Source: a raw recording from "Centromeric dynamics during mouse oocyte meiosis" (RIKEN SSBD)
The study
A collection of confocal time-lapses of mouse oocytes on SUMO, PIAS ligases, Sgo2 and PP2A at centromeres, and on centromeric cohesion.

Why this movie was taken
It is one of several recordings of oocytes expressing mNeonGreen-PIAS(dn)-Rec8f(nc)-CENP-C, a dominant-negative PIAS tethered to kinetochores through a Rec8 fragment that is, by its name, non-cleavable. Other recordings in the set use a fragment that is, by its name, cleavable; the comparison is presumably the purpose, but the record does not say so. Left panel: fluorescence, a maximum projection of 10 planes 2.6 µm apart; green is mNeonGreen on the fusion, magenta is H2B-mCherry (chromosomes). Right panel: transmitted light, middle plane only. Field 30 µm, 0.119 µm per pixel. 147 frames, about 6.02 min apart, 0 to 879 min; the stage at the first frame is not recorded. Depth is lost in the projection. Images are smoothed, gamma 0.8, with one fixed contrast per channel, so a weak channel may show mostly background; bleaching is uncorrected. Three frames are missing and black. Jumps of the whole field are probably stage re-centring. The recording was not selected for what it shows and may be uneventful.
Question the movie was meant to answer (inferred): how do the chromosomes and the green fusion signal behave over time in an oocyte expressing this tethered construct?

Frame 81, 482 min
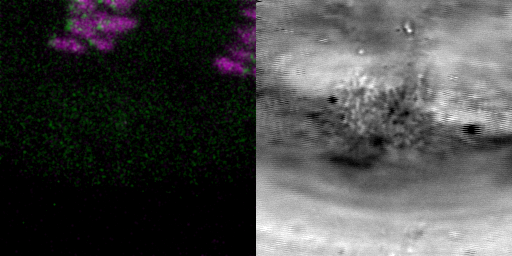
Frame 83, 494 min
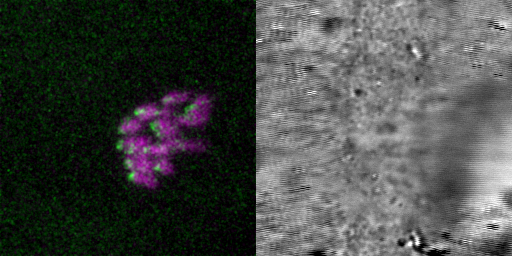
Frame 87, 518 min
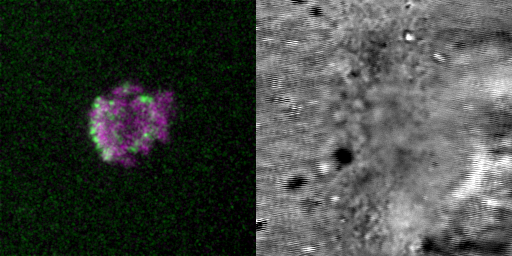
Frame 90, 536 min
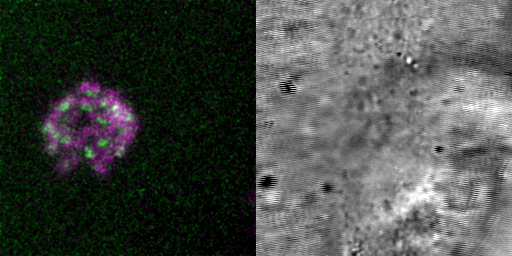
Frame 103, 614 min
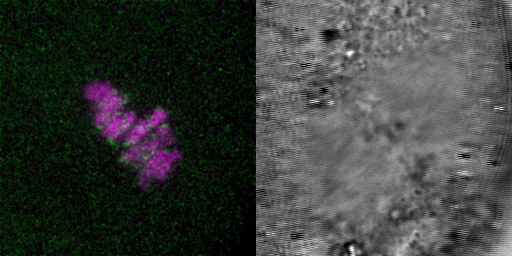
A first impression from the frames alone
Centromeres regain the fusion after anaphase I, then lose the gain as meiosis II begins. Seen: foci that had faded to a low level on the metaphase I plate are clearly brighter by 494-500 min, outline the set at 518-524 min, and are weak again on the scattered chromosomes by 554-572 min. Notes measured about a three-fold rise per unit H2B and a fall of more than half by 554 min. A simple release model predicts only loss or retention. Known: Cdk1 activity falls after anaphase I and returns for meiosis II. Inference: CENP-C binding may follow Cdk1 inversely, so the dose of tethered PIAS at centromeres would peak exactly when pericentromeric cohesion protection has just been used. Other recordings reportedly show the rise too, which argues against a linker effect. A shallower position after re-centring is the main confound.

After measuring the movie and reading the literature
Tethered PIAS briefly coats chromosomes between meiotic divisions
In all five mouse oocytes that could be followed, an engineered centromere-targeted protein brightened over the chromosome mass after the first meiotic division and faded as the chromosomes separated again; in only one of the five did the centromere spots themselves clearly brighten.

What could not be tested comes first. There are no raw z-stacks, no constant centromere marker, no fusion lacking PIAS or CENP-C, and no Cdk1 readout. The cause is therefore open.

In the main oocyte the first reader saw correctly. Green signal that faded in meiosis I returns to the retained chromosomes after anaphase I and is lost as they individualise for meiosis II. Per unit H2B it goes from about 0.26 to 0.59 and back to 0.28 within about 75 minutes. The foci themselves brighten about 1.5-fold, outline the chromosome set, then weaken.

A transient on the whole set occurs in 5 of 5 oocytes that stay in view, three non-cleavable and two cleavable; a sixth left the field. Loss or retention by linker cleavage is thus unlikely to be its cause.

The location needs changing. Only the main oocyte, 1 of 5, shows brighter foci per unit H2B. In the other four they are flat or lower, though crowding in compact masses handicaps that test, and relative to cytoplasm the gain is small or negative. What rises in 5 of 5, about four- to five-fold per unit H2B, is green on chromatin away from foci, and it falls again in 5 of 5. A measure that needs no spot detection, the darkest fifth of chromatin, agrees. A stronger coat of the same kind is present in early prometaphase in 6 of 6.

Could projection have made this? In part. Simulating foci of constant content, an open ring as in the main movie gives far too little off-focus green, and tight balls give less than L13, L7 and L44 show, unless the optics are assumed so blurred that metaphase would look hazy too, which it does not. L36 lies within reach of that artefact. The chromatin-wide claim therefore stands on 4 of 5, with guessed optics. Depth shifts distort some replicates. Bleed-through is too small.

I infer that the fusion binds chromatin more when Cdk1 is low, before full activation and between divisions. This is about an even bet. The reader's narrower idea, that CENP-C binding at centromeres follows Cdk1 inversely, is poorly supported, since the centromere rise appears in one oocyte.

The nearest paper I opened, PMC12436617 (passages), cites a SUMO/PIAS requirement after anaphase I. The source, Ding et al. 2018, was identified from citations but not opened; I recall that it reports PIAS enrichment near centromeres at this stage, which would make recruitment expected. What may remain new is the chromatin-wide pool, meaning that the tether's place and dose are not constant. I did not find it in what could be searched.

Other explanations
1. Crowded, unresolved foci plus maximum projection. This could have produced part of it. Foci-only simulation with a narrow axial spread gives away/top of 0.05 for an open ring (main observed 0.17-0.22) and 0.10-0.11 for tight balls (observed L13 0.19-0.25, L7 0.25-0.39, L44 0.23-0.26, but L36 0.10-0.16). Wider axial spread gives up to 0.26 in balls, but then also predicts 0.17-0.23 in the metaphase plate, against 0.01-0.08 observed. PSF values are guesses. As main cause: about 0.2.
2. Depth/re-centring. H2B brightness also peaks in L13, L7, L36 and L44; cytoplasmic green rises in L13 and L36. Relative to cytoplasm the foci gain little or fall: main 11.7 to 14.6, L13 14.0 to 13.6, L7 11.5 to 14.8, L36 10.5 to 6.8, L44 13.0 to 10.6. Away-from-focus green per H2B still rises in all. About 0.1 as main cause.
3. H2B bleed-through. Bounded by metaphase green/red away from foci (0.02-0.09), so it cannot give the 4-5-fold rise per unit red. Under 0.03.
4. New synthesis from injected mRNA: cytoplasm rises late but this does not explain the fall. Under 0.05.
5. PIAS recruited to SUMO-rich chromosomal/pericentromeric sites: compatible with the best explanation, about 0.4, untested.
6. CENP-C centromere binding inversely following Cdk1 (reader): focal signal per H2B rises in 1 of 5. About 0.1.

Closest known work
Nearest opened: PMC12436617 (passages): same window, cites SUMO/PIAS need after anaphase I; no measurement of this fusion in the passages read.
PMC9194678 (passages): SUMO at pericentromeric heterochromatin and PML co-localising with SUMO around chromosomes after meiotic resumption; similar chromosome-wide theme, but not PIAS and no between-division peak in the passages read.
PMC8629431 (passages): CENP-C DNA-binding fragment used as a centromere tether in oocytes; no tether time course in the passages read.
PMC2652116 (abstract only): in male mouse meiosis several centromere proteins are absent at anaphase/telophase I, opposite direction.
PMC5245964 (title and abstract opening): CDK-regulated CENP-A loading machinery, mitotic analogy.
Ding et al. 2018: closest in subject, not opened.
Left as possibly new: a transient chromatin-wide pool of the tethered fusion in early prometaphase and between divisions.

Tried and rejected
A general centromeric rise: rejected. Brightest foci per H2B went L16 0.94 to 1.33, but L13 1.02 to 0.92, L7 0.59 to 0.61, L36 0.88 to 0.53, L44 0.55 to 0.50. Summed focal signal per set (half the metaphase total) rose in L16 and L13 and was flat in L7, L36 and L44; prominence rose modestly in L13 too. Both are depressed by crowding.
Compaction with constant content: simulated green/H2B equal or lower, never doubled; away-from-foci version in a check, which does not exclude it for L36.
Bleed-through, and off-chromatin haze (about 0-1 a.u. in main; up to 3.6 in L36 and 3.1 in L13 at peak).
Not done or not possible: raw z-stacks, CENP-A/CREST reference, plane-by-plane sums, tether-only control, polar-body set. Absolute sizes between linkers are not comparable since display contrast is set per movie. L13's rise is not smooth: it dips at frames 63-65.
Positive control: the same measure finds the visible early coat.

